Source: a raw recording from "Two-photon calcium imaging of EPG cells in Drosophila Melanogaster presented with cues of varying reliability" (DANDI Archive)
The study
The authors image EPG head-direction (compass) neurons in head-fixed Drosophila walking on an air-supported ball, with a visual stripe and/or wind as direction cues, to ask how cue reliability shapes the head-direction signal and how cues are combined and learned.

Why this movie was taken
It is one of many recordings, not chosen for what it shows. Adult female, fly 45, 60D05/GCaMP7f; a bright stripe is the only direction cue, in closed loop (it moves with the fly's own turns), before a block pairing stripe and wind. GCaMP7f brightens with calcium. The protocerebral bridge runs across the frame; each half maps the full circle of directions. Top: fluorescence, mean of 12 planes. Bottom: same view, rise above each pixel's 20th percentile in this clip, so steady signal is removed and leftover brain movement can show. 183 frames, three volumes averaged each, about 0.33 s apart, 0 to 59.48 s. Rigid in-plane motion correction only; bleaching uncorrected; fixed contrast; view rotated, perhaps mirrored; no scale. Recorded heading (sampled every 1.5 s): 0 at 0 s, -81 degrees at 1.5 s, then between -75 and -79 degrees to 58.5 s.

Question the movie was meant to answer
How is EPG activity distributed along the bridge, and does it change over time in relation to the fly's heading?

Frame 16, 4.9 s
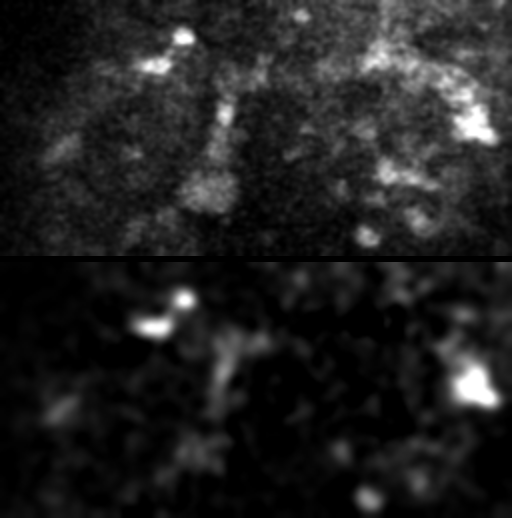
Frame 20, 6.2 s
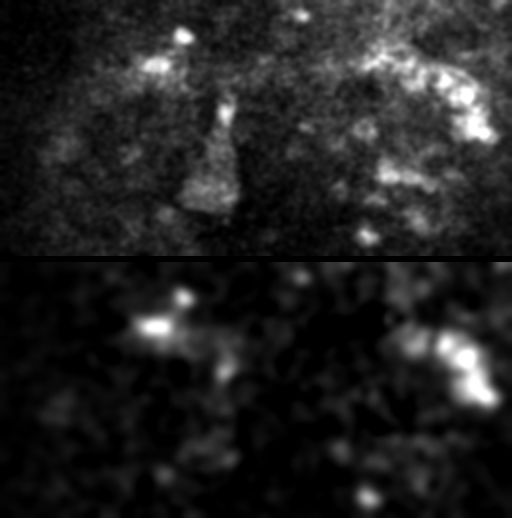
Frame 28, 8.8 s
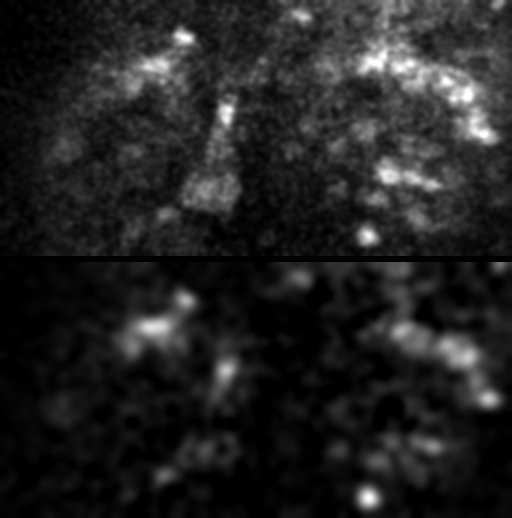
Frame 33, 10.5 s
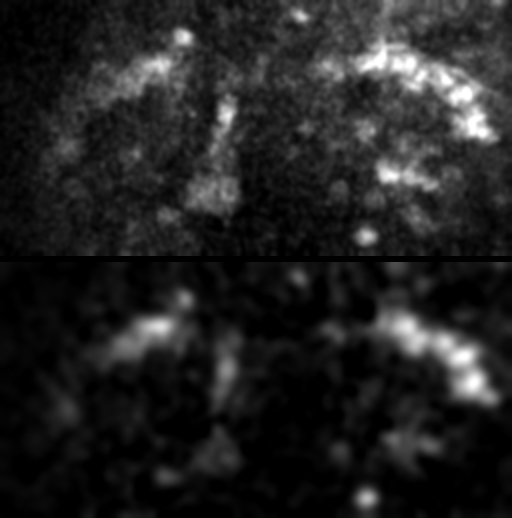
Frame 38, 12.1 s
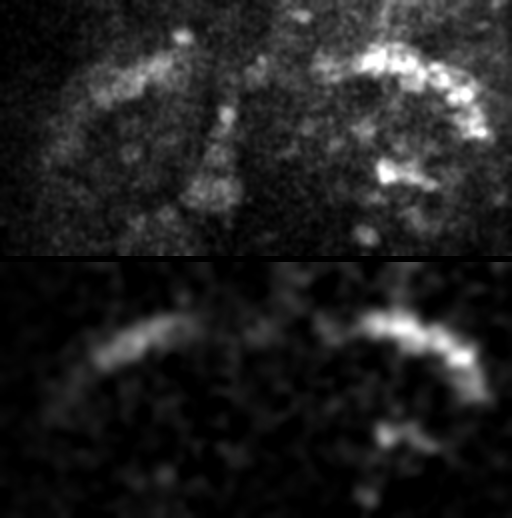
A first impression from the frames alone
The paired EPG bump drifts about half a turn while recorded heading stays within about 4 degrees. From the hold at the seam (to about 4.9 s), the bump moves inward, wobbles back briefly at 6.5 s, passes its pre-turn position near 10.5 s and is medial by 15.7 s. The two halves move in the matching directions expected of one paired bump, so this is not noise in one arm. It first undoes the displacement made by the turn, then overshoots. In another recording of this fly the bump stayed within about 30 degrees during holds of up to 17 s. Inference: weak anchoring by the stripe at this stage, or self-motion or intended-turn drive that did not rotate the ball. Heading is sampled only every 1.5 s, so brief turns could be missed, but a lasting one could not. Much of the drift precedes the depth shift near 11 to 12 s.

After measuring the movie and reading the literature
Fly's compass signal shifts while fly seems still
In one recording of a tethered fly whose recorded direction had stopped changing, the bump of activity in its compass neurons ended up roughly half a circle away within about ten seconds, and then faded out.

EPG neurons hold a fly's sense of direction as one bump of activity, written twice across the protocerebral bridge. It should move when the fly turns and stay when it does not. In this minute the fly turns 81 degrees at the start, and its recorded heading, sampled every 1.5 s, then stays within 4 degrees.

The tests that would settle the cause cannot be run: stripe position, ball velocity, full-rate heading, leg video and single image planes are all missing. What follows is about what the bump did, not why.

The opening turn moves the decoded bump 74 degrees, so the readout follows a real turn. Between 4.6 and 15.4 s the bump then shifts the other way by 141-236 degrees in 16 of 16 ways of decoding it, at 3.4-7.3 noise SD. So it undoes the turn and goes past. Both halves move in the same sense. Two of two cell bodies that I matched by eye to this fly's other recording light up in the order expected.

The route is less certain than I first reported. A depth change at 11-12 s falls in the middle. Before it, the shift is anywhere from 36 to 195 degrees depending on the baseline, although the right arm alone gives 41-105. In one setting the signal nearly vanishes at 13.4 s, so a jump or crossfade is possible. The widening I described earlier also depends on the baseline, and other holds widen without large shifts. I withdraw it as a special feature.

In five other movies no hold shows a shift near half a turn. Nine holds range over 7-37 degrees, and one, in another fly, reaches 59. The same fly later holds within 29 degrees in four of four holds. In a third fly the bump fades almost completely with its phase within about 33 degrees, so fading need not produce a shift.

A weakly anchored bump losing its drive as the fly stops fits best, at about 40%. Struggling without rotating the ball, a stripe or tracking fault, and an imaging artefact inflated by the depth change all remain open.

The source passages that I read do not report it, and the accuracy measure there leaves out immobile moments. The nearest opened work measures drift in standing flies in darkness and finds it mostly near zero. What is left as new is one large case under a bright stripe, worth checking in the full-rate data.

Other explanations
1. Turning drive that did not rotate the ball: struggling, grooming, or a stuck or lifted ball (about 25%). For: heading jitters by up to 4 deg from 4.5 to 13.5 s, then goes almost flat, and the brain shifts in depth at 11-12 s. Against: nothing direct; no leg video or ball velocity.

2. Stripe or heading record wrong: stripe moved without the ball, tracking freeze, synchronisation slip (about 20%). For: stripe position is not given. Against: the 81-deg turn and 74-deg bump shift coincide, and in this fly's other recording 4 of 4 large turns move the bump in the matching direction. These argue against gross desynchronisation only.

3. Imaging artefact accounts for much of the shift, through depth change, baseline choice or fading (about 15%). For: depth changes mid-event; size before it is 36-195 deg by baseline; late signal is only 3.4-7.3 noise SD. Against: direction and end point hold in 16 of 16 analyses; some medial sites rise rather than decay; within-state centroids move both before and after the depth change; two cell bodies agree.

4. Visual re-anchoring to a stored offset (variant of the best explanation). For: the shift first undoes the turn. Against: it goes beyond, and the bump fades rather than sharpens.

5. Jump or crossfade instead of travel (about how, not why). For: near-zero vector at 13.4 s in one setting; middle sites peak together. Against: a two-pattern mixture leaves 20-28% unexplained at 7.8-12.4 s versus about 1% from noise. Undecided.

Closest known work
Nearest opened: PMC11537979 (Noorman 2024; passages read). It measures EPG bump drift in flies standing on a ball in darkness; drift is strongly peaked at zero, with the bump persisting for several seconds in some epochs. Same: bump drift without movement. Differs: darkness, and typical drift small. Left as new: one large case with a bright stripe, followed by fading.

PMC5440168 (Turner-Evans 2017; passages read): E-PG bump drifts from heading in darkness, with larger low-frequency shifts cited to Seelig and Jayaraman 2015. Same decoupling; differs in darkness and walking.

PMC9729112 (Fisher 2022; passages read): bump amplitude is higher with faster rotation; slow representational drift over minutes. Differs in timescale.

PMC9477501 (connectome; passages read): states the heading signal persists when flies stand still in darkness. Opposite outcome.

PMC12321575 (source; passages read): wider bump with less accurate heading encoding.

PMC10060160 (mouse; abstract only): drift without referents.

Seelig and Jayaraman 2015 could not be opened.

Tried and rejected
Could processing have made it? Mean of 12 planes: partly possible, since a depth change at 11-12 s alters what is averaged; single planes are not available. Averaging 3 volumes (0.33 s): cannot make a 10-s shift. Excerpting: the clip was chosen as the most-turning of three random stretches and this event was picked by a reader, so it says nothing about frequency. The 20th-percentile panel was not used for measurement.

Measurements against my reading:
- Size by 10.5 s is 36-195 deg and by 12.4 s 25-177 deg, depending on baseline and sites.
- Vector near noise at 13.4 s with the 235-px period, and only 1.0-1.9 SD at 11.8 s in the analysis without the midline sites.
- Left and right differ by about 60 deg at 12.4 s.
- Widening before the depth change vanishes with a baseline from that period, and other holds widen too without large shifts (40 to 76 px in this fly's other recording, 32 to 64 px in fly 37).
- No repeat near half a turn in 5 other movies.
- The 'compact patch' lies beside a cell body that rises and falls with it, so it may not be pure bridge.

Rejected: in-plane motion (<1 px); fading alone as a general cause of shifts (fly 38); any phase reading after about 20 s in this movie.

